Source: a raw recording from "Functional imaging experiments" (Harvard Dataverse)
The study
Two-photon imaging of one mushroom body output neuron type (MBON03, MBON04 or MBON22) in 27 tethered adult flies, each recorded in five 5-min trials labelled alone, before, during, after-1h and after-2h. Flies appear, from file labels, to be single-housed, group-housed, or single-housed with no second fly introduced.

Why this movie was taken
It is trial 1 of 5 (alone, 10 min after mounting), the control trial of a single-housed female Drosophila never given a second fly. She is head-fixed on an air-supported ball; walking is not shown and there is no timed stimulus. MBON22 (MBON-calyx) neurites express GCaMP6s and tdTomato. Three panels show one field: top, GCaMP6s (green, calcium); middle, GCaMP6s dF/F (black 0 or less, through purple and orange, to pale yellow 2 or more; F0 is each pixel's 20th percentile, dim pixels damped); bottom, tdTomato (magenta, calcium-insensitive). Single plane, 0.386 µm/pixel, orientation unknown. 300 frames, 1.00 s apart, each the mean of 8 raw frames; rigidly aligned on tdTomato, smoothed, edges filled by reflection, contrast fixed. Focal drift, deformation and bleaching are uncorrected, so changes shared with tdTomato may not be calcium. The authors excluded the first minute because of a possible effect of laser-scanning onset.

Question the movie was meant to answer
Does calcium signal in MBON22 neurites vary over 5 min in a fly alone, and if so where, when, and independently of tdTomato?

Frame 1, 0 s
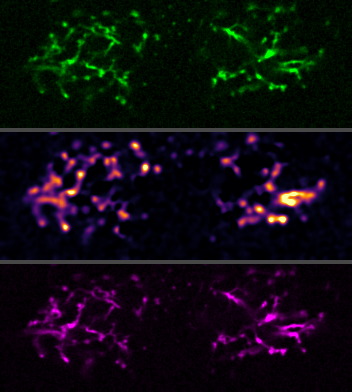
MBON22, an atypical mushroom body output neuron, collects input in the calyx, the neuropil where olfactory projection neurons drive Kenyon cells. In other work, one such cell per hemisphere spreads dendrites through the calyx, posterior pedunculus and lateral horn and sends terminals to the crepine on both sides of the brain (PMC4273437). The two mirror-image arbors cut by this plane have centres about 71 µm apart. That is probably too close for the left and right calyces, so they may be the two crepine arbors, with the bead-like swellings as output boutons, though orientation is not given. Depolarisation or spiking should let calcium in and brighten GCaMP6s, while tdTomato reports only how much neurite is in focus. With no partner and no timed stimulus, this trial asks how much the calcium signal varies spontaneously.

The neurites begin well above their own later low-fluorescence level: dF/F is raised across both arbors and strongest in a parallel bundle and neighbouring beads on the outer side of one arbor. The elevation is uneven, since inner branches of that same arbor are bright in GCaMP6s yet weak in dF/F, so resting brightness does not explain it. This could be raised calcium, perhaps a response to scan onset, but tdTomato is also bright in the outer bundle, and later focal drift or bleaching would make the first frame look high; one frame cannot decide.

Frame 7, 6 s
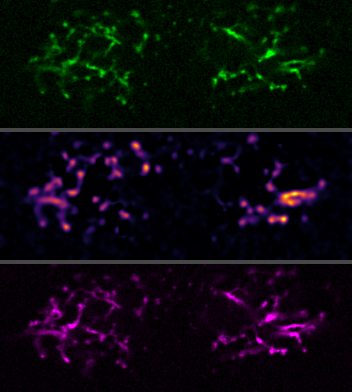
GCaMP6s signal in the MBON22 neurites falls within the first 3 s and then levels off. Relative to tdTomato it drops by about a quarter in the outer neurites of both arbors and by about a sixth in the inner ones, while tdTomato keeps nearly the same brightness and branch pattern, so a change of focus does not explain it. The small dF/F recovery at 4 s and loss by 6 s are shared largely with tdTomato in the bundle, so they are not a distinct calcium event.

The fall is widespread rather than local, and the outer bundle and its neighbouring beads stay the most elevated. Other trials of this fly also open with a fall of both the outer and inner signals over the first seconds. That repetition points to an effect of scan onset: either the neurons respond to the light, or the indicator itself changes under new illumination. This recording cannot separate the two, so the fall should not be read as spontaneous waning of synaptic drive.

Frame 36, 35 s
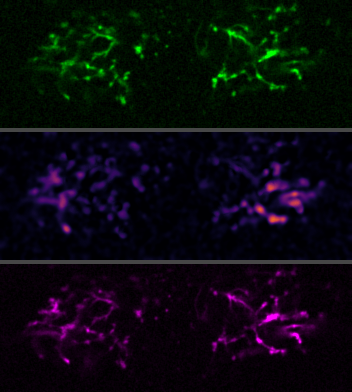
MBON22 probably goes through a calcium rise shared by both arbors, high from about 16 to 25 s with a brief sag near 20 s. Between 6 and 24 s the outer neurites of both arbors brighten by about 35-50% in GCaMP6s, including the curved process by the bundle, the paired beads and the opposite branch tip, while their tdTomato changes by roughly 10% or less. Relative to tdTomato the inner neurites gain only about half as much. Bleaching and focus are both poor explanations. Common drive to the left and right cells is one possible cause; a single cell feeding both arbors would also make them rise together.

The decline to 34-35 s is more mixed. tdTomato changes too: the outer bundle blurs, and a curved branch in each arbor and a thin inner loop sharpen, so different neurites have entered the plane. Corrected for tdTomato, the outer signal falls only 10-15%, far less than dF/F suggests. The weak dF/F that spreads onto inner branches comes mainly with the change of plane. Neurites that were in focus early and later leave focus have a low F0, which exaggerates the bundle's early prominence.

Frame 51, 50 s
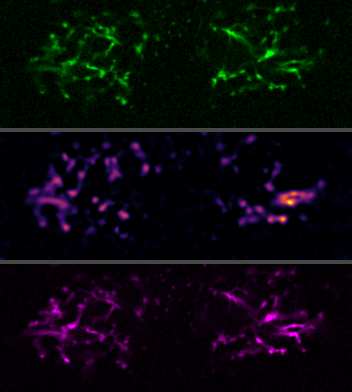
MBON22 shows at most a small calcium rise here; much of the change probably comes from brain movement bringing different neurites into the plane. dF/F is weak and diffuse at 42 s, when the thin inner branches seen at 35 s reappear, then climbs by 48-50 s in the outer bundle, the beads beside it and the outer branches of the opposite arbor. tdTomato follows: the bundle, blurred at 35 s, resolves into sharp parallel processes at 50 s, while the curved branches fade in both channels. A cell-wide depolarisation should also lift the inner branches that stay in view, yet several near the bundle fall to baseline.

From 40 to 49 s the outer neurites gain about 25% in GCaMP6s but also about 10% in tdTomato, so a rise of roughly 10% remains that focus does not obviously explain. It is much smaller than the rise at 16-25 s, which tdTomato did not follow. Muscle contraction or posture changes could move the brain, but neither is shown.

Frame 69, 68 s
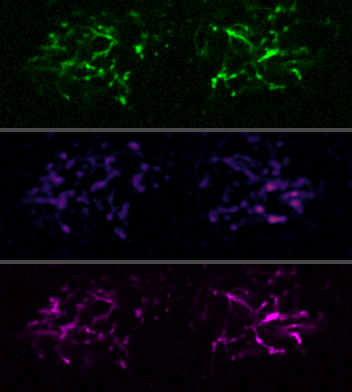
Calcium in the outer MBON22 neurites probably falls modestly in both arbors between 50 and 56 s. dF/F drops in the outer bundle, the beads beside it and the opposite arbor. tdTomato still shows the bundle as parallel processes but dims too, by 5-18%, so about half the loss is focus or bleaching and the remaining fall is 10-15%. Reduced drive common to both arbors is one possible cause.

A weaker rise by about 61 s has a different shape: inner branches and the bead cluster between the arbors gain 17-30% in GCaMP6s with tdTomato up 5% or less, while the bundle gains nothing. Inner calcium may have risen slightly, but the focus shifts at the same time and the inner neurites' ratio to tdTomato also changed with the plane around 30 and 45 s, so this is not a secure event.

By 68 s a different set of neurites is in the plane. tdTomato fades in parts of the bundle while the curved branch and thin inner loop sharpen, much as at 35 s. The brain thus seems to move back and forth between similar positions, and the weak, even dF/F now cannot be read simply as lower calcium.

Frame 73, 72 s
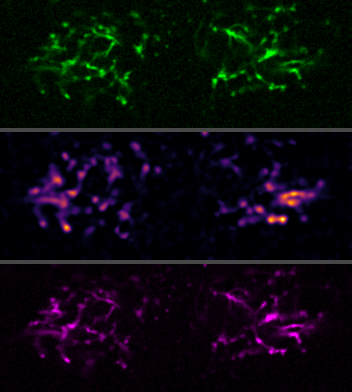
MBON22 raises its calcium again in the outer neurites of both arbors, building over about 3-4 s. dF/F climbs in the outer bundle, in the paired beads below it, and across the outer branches and one branch tip of the opposite arbor. The curved process beside the bundle is the best evidence: its GCaMP6s gains about 36% while its tdTomato gains only 5%. The branch tip and paired beads brighten by 90% and 60%, but tdTomato there also rises by 38% and 20%, so part of their gain is focus. Corrected for tdTomato, the outer neurites of the two arbors rise by about a quarter together. GCaMP6s can respond faster than this, so the climb suggests sustained or accumulating drive rather than one brief burst.

Inner branches beside the bundle do not join in: relative to tdTomato they stay flat or dip slightly. The rise therefore belongs to the outer neurites and is not cell-wide. Coming after the first minute, it is harder to attribute to scan onset than the initial elevation.

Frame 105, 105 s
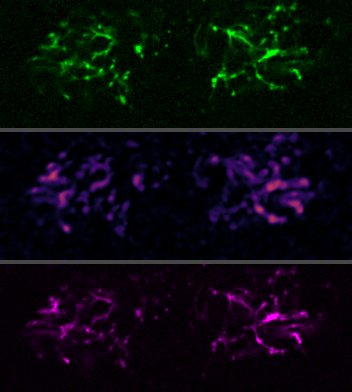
MBON22 drops its calcium sharply at about 80 s in the outer neurites of both arbors and then raises it again, reaching its highest level after the first minute at about 98-104 s. Between 75 and 80 s GCaMP6s falls by 40-50% in the bundle's curved process, the paired beads and the opposite branch tip, while their tdTomato falls only 5-13%. About a quarter of the signal returns within 4 s in an almost unchanged plane. Focus cannot explain this dip, and it is equal in the two arbors, so it argues for shared drive rather than separate inputs. From 88 s the outer neurites stay high with several brief sags, which suggests sustained or repeated drive.

The inner branches hardly take part: their signal relative to tdTomato changes by only a few percent through the dip.

Between 104 and 105 s the brain shifts again: the curved branch and thin inner loop sharpen in both channels and gain weak dF/F, so that spread is mostly new neurite in the plane. The outer calcium begins to fall at the same time, by a little under 10%, beyond what tdTomato loses.

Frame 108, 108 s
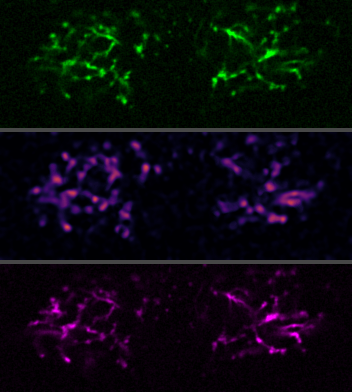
MBON22 calcium drops in the outer neurites of both arbors at 106 s and recovers only slightly by 108 s. In one second GCaMP6s falls by about 20% in the bundle, its curved process, the paired beads and the opposite branch tip, while tdTomato there is unchanged or slightly brighter, so this is a secure fall and not a focal one. It continues a decline that began at about 104 s and takes about a quarter of the outer signal within 2 s. Such a fast loss fits an abrupt end of drive to both arbors, followed by calcium clearance and indicator decay.

The apparent recovery by 108 s is mostly brain movement. GCaMP6s and tdTomato brighten together in the bundle, paired beads and branch tip as the thin inner loop fades and the bundle separates into finer parallel processes, leaving a real gain of about 10%. In the opposite arbor dF/F becomes more widespread as additional fine branches come into focus, so opposite changes in neighbouring neurites there are not good evidence for local input, nor is that arbor's larger gain evidence that the two arbors are driven separately.

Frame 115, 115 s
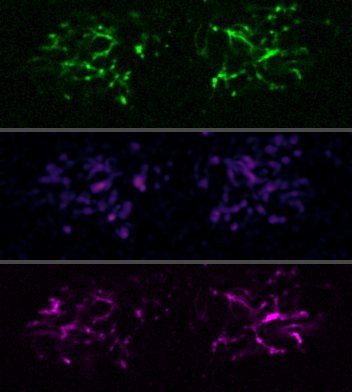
MBON22 loses more calcium in the outer neurites of both arbors, falling by about 15% between 109 and 111 s to a low it then holds. dF/F sinks steadily in the bundle, the paired beads and most of the opposite arbor while tdTomato dims only 4-7%, so this part is not easily blamed on focus. Waning drive common to the two arbors, with calcium then cleared from the neurites, would explain it. Inner neurites keep their signal relative to tdTomato, so the loss again belongs to the outer group.

From about 113 s brain movement reshapes the pattern. By 115 s the opposite branch tip and the paired beads have dimmed further, but tdTomato dims with them by 15-20%, so no additional calcium fall is shown. The outer bundle blurs, while a thin process on the inner side of the bundle's arbor appears in both channels. Weak dF/F spreads along inner branches, and an inner bead cluster of the opposite arbor brightens in both channels, so these gains are not secure local calcium rises.

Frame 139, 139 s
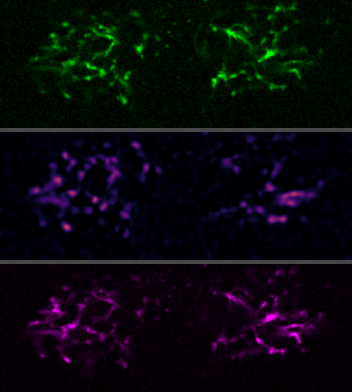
MBON22 stays at low calcium in its outer neurites from 115 to about 131 s, with a slight bump near 124 s, then raises it in both arbors within about 3 s. From 130 to 134 s the curved process by the bundle and the opposite outer branches gain 40-60% in GCaMP6s with tdTomato nearly constant, and the paired beads and branch tip brighten although their tdTomato is dimmer. Inner neurites do not change relative to tdTomato. Renewed drive shared by the two arbors would fit. The rise appears while the thin inner loop is in view, so strong outer signal is not confined to the focal position of the earlier peaks.

At 132 s the brain makes a brief focal excursion: the opposite branch tip loses over 40% of its tdTomato in one second, so the near-baseline dF/F of that moment is partly optical. By 139 s another shift brings the bundle, paired beads and branch tip into sharper focus. Their dF/F looks highest then, but tdTomato gains as much or more, and the corrected outer signal is already below its 135-138 s level.

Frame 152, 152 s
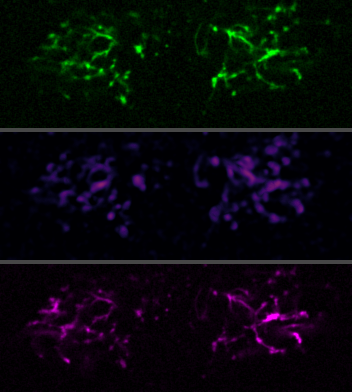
MBON22 holds moderately raised calcium in the outer neurites of both arbors, with two small lapses. The signal relative to tdTomato is reduced at 139-141 s, regains some by 143 s, loses about 10% by 146-147 s and regains it by 149 s. The later lapse is the clearer one: from 143 to 146 s the paired beads, the opposite branch tip and the bundle lose 17-31% of their GCaMP6s while tdTomato keeps almost the same pattern and brightness. A modest lapse in shared drive is more likely than loss of focus. Inner branches gain slightly over the same seconds, so the elevation near 150 s is not a cell-wide rise.

Between 150 and 152 s the brain shifts abruptly. The bundle blurs and the thin inner loop appears, so the move of dF/F onto inner branches and the inner bead cluster is mostly a change of neurite in the plane. The dimming of the branch tip and paired beads is matched by their tdTomato, so no calcium fall is shown at that moment.

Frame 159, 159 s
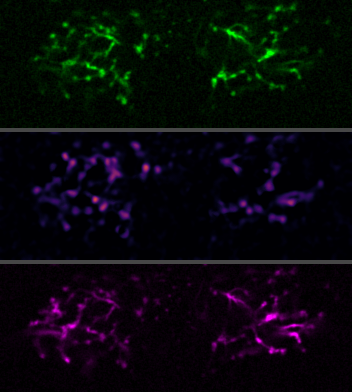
MBON22 loses about a quarter of the calcium signal in the outer neurites of both arbors between about 154 and 158 s, and only begins to regain it at 159 s. The fall is the secure event: the bundle, its curved process and the opposite outer branches lose 20-24% of their GCaMP6s while tdTomato in them is unchanged or brighter, because the bundle is resolving into focus as the thin inner loop leaves the plane. Inner neurites lose about half as much relative to tdTomato. A pause in the drive shared by the two arbors, with calcium then cleared, would fit.

The apparent jump in dF/F at 159 s is mostly focus. In that second the bundle, paired beads and opposite branch tip brighten by 20-35% in GCaMP6s, but tdTomato brightens by 7-24% too, leaving a gain of about 10%. The opposite arbor's inner beads look most prominent because they have just come into focus; relative to tdTomato the inner neurites do not rise. A burst of drive with an abrupt onset is therefore not shown, nor is local input.

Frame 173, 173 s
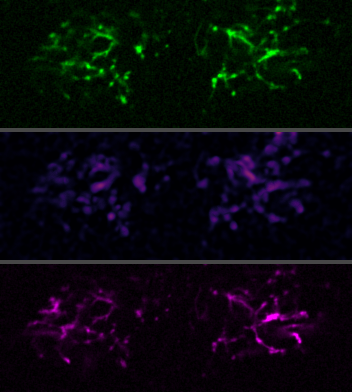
MBON22 raises its outer calcium by more than half in both arbors between 158 and 164 s, in an almost fixed plane. GCaMP6s gains 35-70% in the bundle, its curved process, the paired beads and the opposite branch tip while their tdTomato stays within a few percent or falls. Inner neurites gain at most 4% relative to tdTomato. The climb is steady, about 10% per second, and the signal then dips by 15-20% at 166 s and rebounds by 168 s, again without tdTomato. Fluctuating drive common to the two arbors fits this; focus does not. The opposite arbor's inner beads lose the prominence they had at 159 s as its outer branches gain, which further weakens any case for local input there.

At 168-171 s the inner branches look more elevated, but their gain relative to tdTomato is small and slow.

By 173 s the brain moves again: the bundle blurs and the curved branch and thin inner loop sharpen in both channels. Outer calcium falls slightly too, by 10-15% beyond the loss in tdTomato; the inner gains are mainly new neurite in the plane.

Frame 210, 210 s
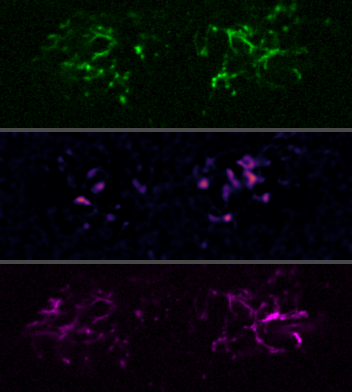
MBON22 lets its outer calcium dip by 185 s, raises it to a plateau at about 191-195 s, then loses about 40% of it by 210 s. The rise comes in two steps, at about 186 and 191 s: GCaMP6s gains 35-55% in the bundle, its curved process, the paired beads and the opposite outer branches and tip, while tdTomato keeps nearly the same pattern with the thin inner loop in view. Strong outer signal therefore does not require one focal position. Inner branches gain about 9%.

The fall is equally secure. By 204 s the outer neurites have lost about half their GCaMP6s while tdTomato in them dims by less than 10%, and inner branches are unchanged, so the loss is calcium confined to the outer group of both arbors. An end of shared drive would fit. By 210 s focus adds to it, because the paired beads and the opposite branch tip also lose about a third of their tdTomato.

Meanwhile isolated inner beads and branches reach high dF/F. Their GCaMP6s and tdTomato rise and fall together, so they are neurites with a low F0 entering the plane, rather than local calcium hotspots.

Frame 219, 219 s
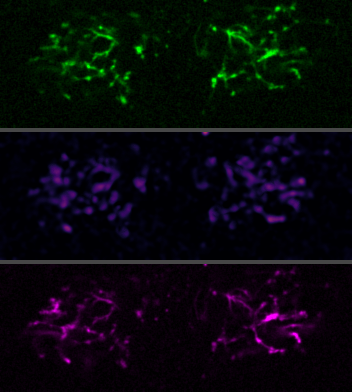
MBON22 raises its outer calcium by nearly half in both arbors between about 213 and 219 s, after the low at 210-213 s. GCaMP6s climbs in the bundle, its curved process, the paired beads and the opposite branch tip; tdTomato also sharpens there, by 10-30%, but the curved process gains about 54% against 9% in tdTomato, so most of its rise is calcium. The elevation looks modest in dF/F, yet relative to tdTomato the outer signal returns close to its earlier high level. Drive common to the two arbors would fit.

Inner branches of both arbors look elevated at the same time, but relative to tdTomato they are unchanged. The even appearance comes from neurites of different F0 sharing the plane, and a cell-wide depolarisation is not shown.

The isolated inner beads peak at 213 s while the bundle stays near baseline, then drop by 215 s as dF/F begins to spread to other neurites. tdTomato follows them, which supports low-F0 neurites passing through focus.

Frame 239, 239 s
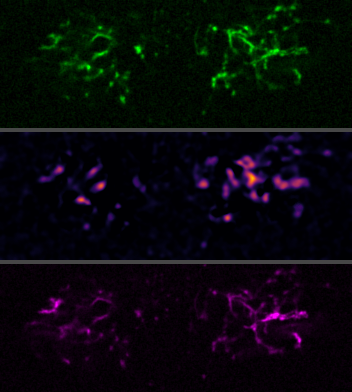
MBON22 keeps its outer calcium high but unsteady, with at least two clear rises in both arbors. After a dip at 222 s the outer neurites regain roughly a quarter of their signal by 225 s, with GCaMP6s up 16-35% and tdTomato nearly constant. A second dip near 230-231 s is followed by a rise to about 235 s that reaches the highest outer level since 195 s. tdTomato strengthens in the paired beads and branch tip during that rise, but the bundle's curved process gains GCaMP6s with little tdTomato change, and the corrected outer signal climbs by about 40%. Inner neurites do not follow either event. Repeated bouts of drive shared by the two arbors would fit.

The intense signal at inner branch points of the bundle's arbor appears at 229 s, weakens by 236 s and returns stronger at 239 s. By then tdTomato has changed: the bundle narrows to one long process, its curved branch fades and much of the opposite arbor dims. The inner spots brighten in tdTomato as well, so they are low-F0 neurites coming into focus, not local synaptic input. Outer calcium is falling slightly by 239 s, by 10-15%.

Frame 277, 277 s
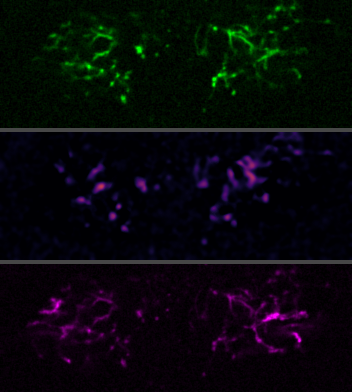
MBON22 drops its outer calcium by nearly 40% in both arbors between 239 and 245 s, then by about 20% more to a low at 251-257 s. This is among the most secure falls in the trial: GCaMP6s dims in the bundle and its curved process while their tdTomato brightens, and inner neurites keep their signal relative to tdTomato. Waning drive common to the two arbors would fit.

At about 258-259 s the outer calcium returns abruptly, rising by about 40% within 3 s, and is highest near 266-272 s, where it is about 60% above the low. The bundle, its curved process, the paired beads and the opposite outer branches and tip all gain with little tdTomato change. By 277 s about a quarter is lost again. dF/F shows this bout poorly, because dim late fluorescence keeps these neurites near their F0.

The inner branch points and beads follow another course, standing out at 239, 252 and 274 s. They brighten and fade together in GCaMP6s and tdTomato, so they are low-F0 neurites moving through the plane, rather than sustained or local calcium.

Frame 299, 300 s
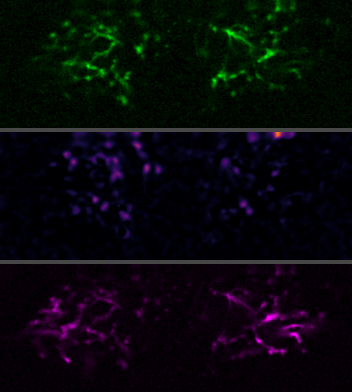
MBON22 ends the trial with low calcium in the outer neurites of both arbors and only small fluctuations after 277 s. At 281 s dF/F jumps in the inner branch points of the bundle's arbor and in one inner bead of the opposite arbor, but falls in the bead cluster between them while the bundle stays near baseline. By 285 s most of this reverses. tdTomato changes in the same direction in each of these places, so a small focal shift explains the pattern and no local input is needed.

Between 296 and 300 s the brain moves. The thin inner loop fades in both channels and the strong inner dF/F goes with it, as expected of neurites passing through the plane. The bundle again resolves into bright parallel processes in tdTomato, yet its dF/F stays near baseline, as does the opposite branch tip's. A sharp bundle is thus not enough to produce high signal, which favours real calcium in earlier peaks, although bleaching lowers this one.

Over the trial, calcium fluctuates spontaneously in the outer neurites of both arbors together, over about a twofold range, while the inner neurites change little relative to tdTomato; local events are not shown.

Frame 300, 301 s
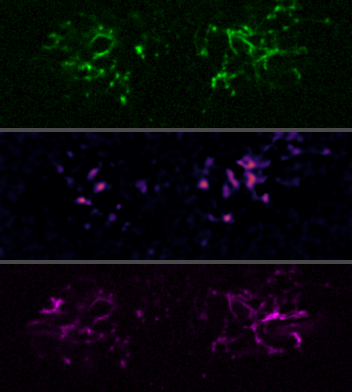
MBON22 shows no secure calcium event in this last second; the brain probably shifts again and carries different neurites through the plane. The thin inner loop and a forked inner process of the bundle's arbor reappear in both GCaMP6s and tdTomato, and dF/F jumps mainly along these returning neurites. In the opposite arbor, some beads gain dF/F while inner branches that were raised at 300 s lose it, and two small beads between the arbors fade in both channels. Shared excitatory drive would not readily produce such opposite changes, whereas a focal shift would. Local synaptic input to individual branches cannot be excluded.

Neurites that stay in view give the steadier reading: the bundle's long main process and the opposite arbor's outer branches remain bright in tdTomato, yet their dF/F stays near baseline. Calcium there probably remains low. The return of inner dF/F with the loop strengthens the 300 s reading, so the overall conclusion stands.

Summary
MBON22 collects input in the calyx and sends terminals to the crepine on both sides (PMC4273437). The two arbors lie about 71 µm apart, probably too close for left and right calyces, so they may be bilateral terminals; orientation is unknown.

The neurites fall into two groups, each present in both arbors. Outer neurites (the bundle, its curved process, the paired beads, the opposite outer branches and tip) vary about twofold in GCaMP6s relative to tdTomato. Inner neurites, with about three times more GCaMP6s per tdTomato, drift upward but fluctuate by only a few percent. After an opening fall, outer signal was high at 16-25, 72-77, 98-104, 135-138, 160-170, 191-195, 219-239 and 259-272 s, and low near 80, 111-131, 157, 203-213 and 250-257 s, ending low.

The brain also moved, notably near 35, 68, 105, 132, 152, 173, 210, 239, 281 and 300 s. tdTomato in the arbors lost about half its brightness, so bleaching and drift contribute to the declining dF/F.

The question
Yes: the calcium signal varies over 5 min in this fly alone, well after the excluded first minute. Where: in the outer neurites of both arbors, with little in the inner ones. When: in bouts lasting several to about 25 s, separated by falls. The clearest changes are the falls at 75-80, 104-106, 153-157, 195-204 and 239-250 s, and the rises at 131-135, 158-164, 184-191, 213-219 and 256-259 s. Independently of tdTomato: mostly. tdTomato pattern explains only about 10-20% of the slow-trend-corrected outer variation, and large differences remain between frames with closely matched planes. The opening fall recurs in other trials of this fly and is probably a scan-onset effect. Bright inner spots at 210-213, 239, 252, 274, 281 and 301 s track tdTomato and are not calcium events. What drives the outer bouts was not recorded.

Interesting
1. Outer and inner neurites behave independently (correlation about 0.1), although each group is shared between arbors. The same division appears in three other trials of this fly. They may be different compartments of MBON22, or a second labelled cell type. I am confident of the division, not its cause. Single-cell labelling or photoactivation from one arbor, then imaging, would test it.

2. Outer signals in the two arbors correlate at about 0.99 with no lag at 1 s, while the inner neurites do not follow, so laser fluctuation is unlikely. Shared drive to left and right cells, or cells that each feed both arbors, would explain it. Synchrony is certain, its cause open. Silencing or ablating one cell, with ball tracking, would separate these and test walking or arousal.

3. Brain shifts and changes in outer calcium are not linked second by second (correlation about 0), so falls that coincided with shifts may be chance. Slower links to posture remain possible. Filming legs, proboscis and abdomen during volumetric imaging would test this.

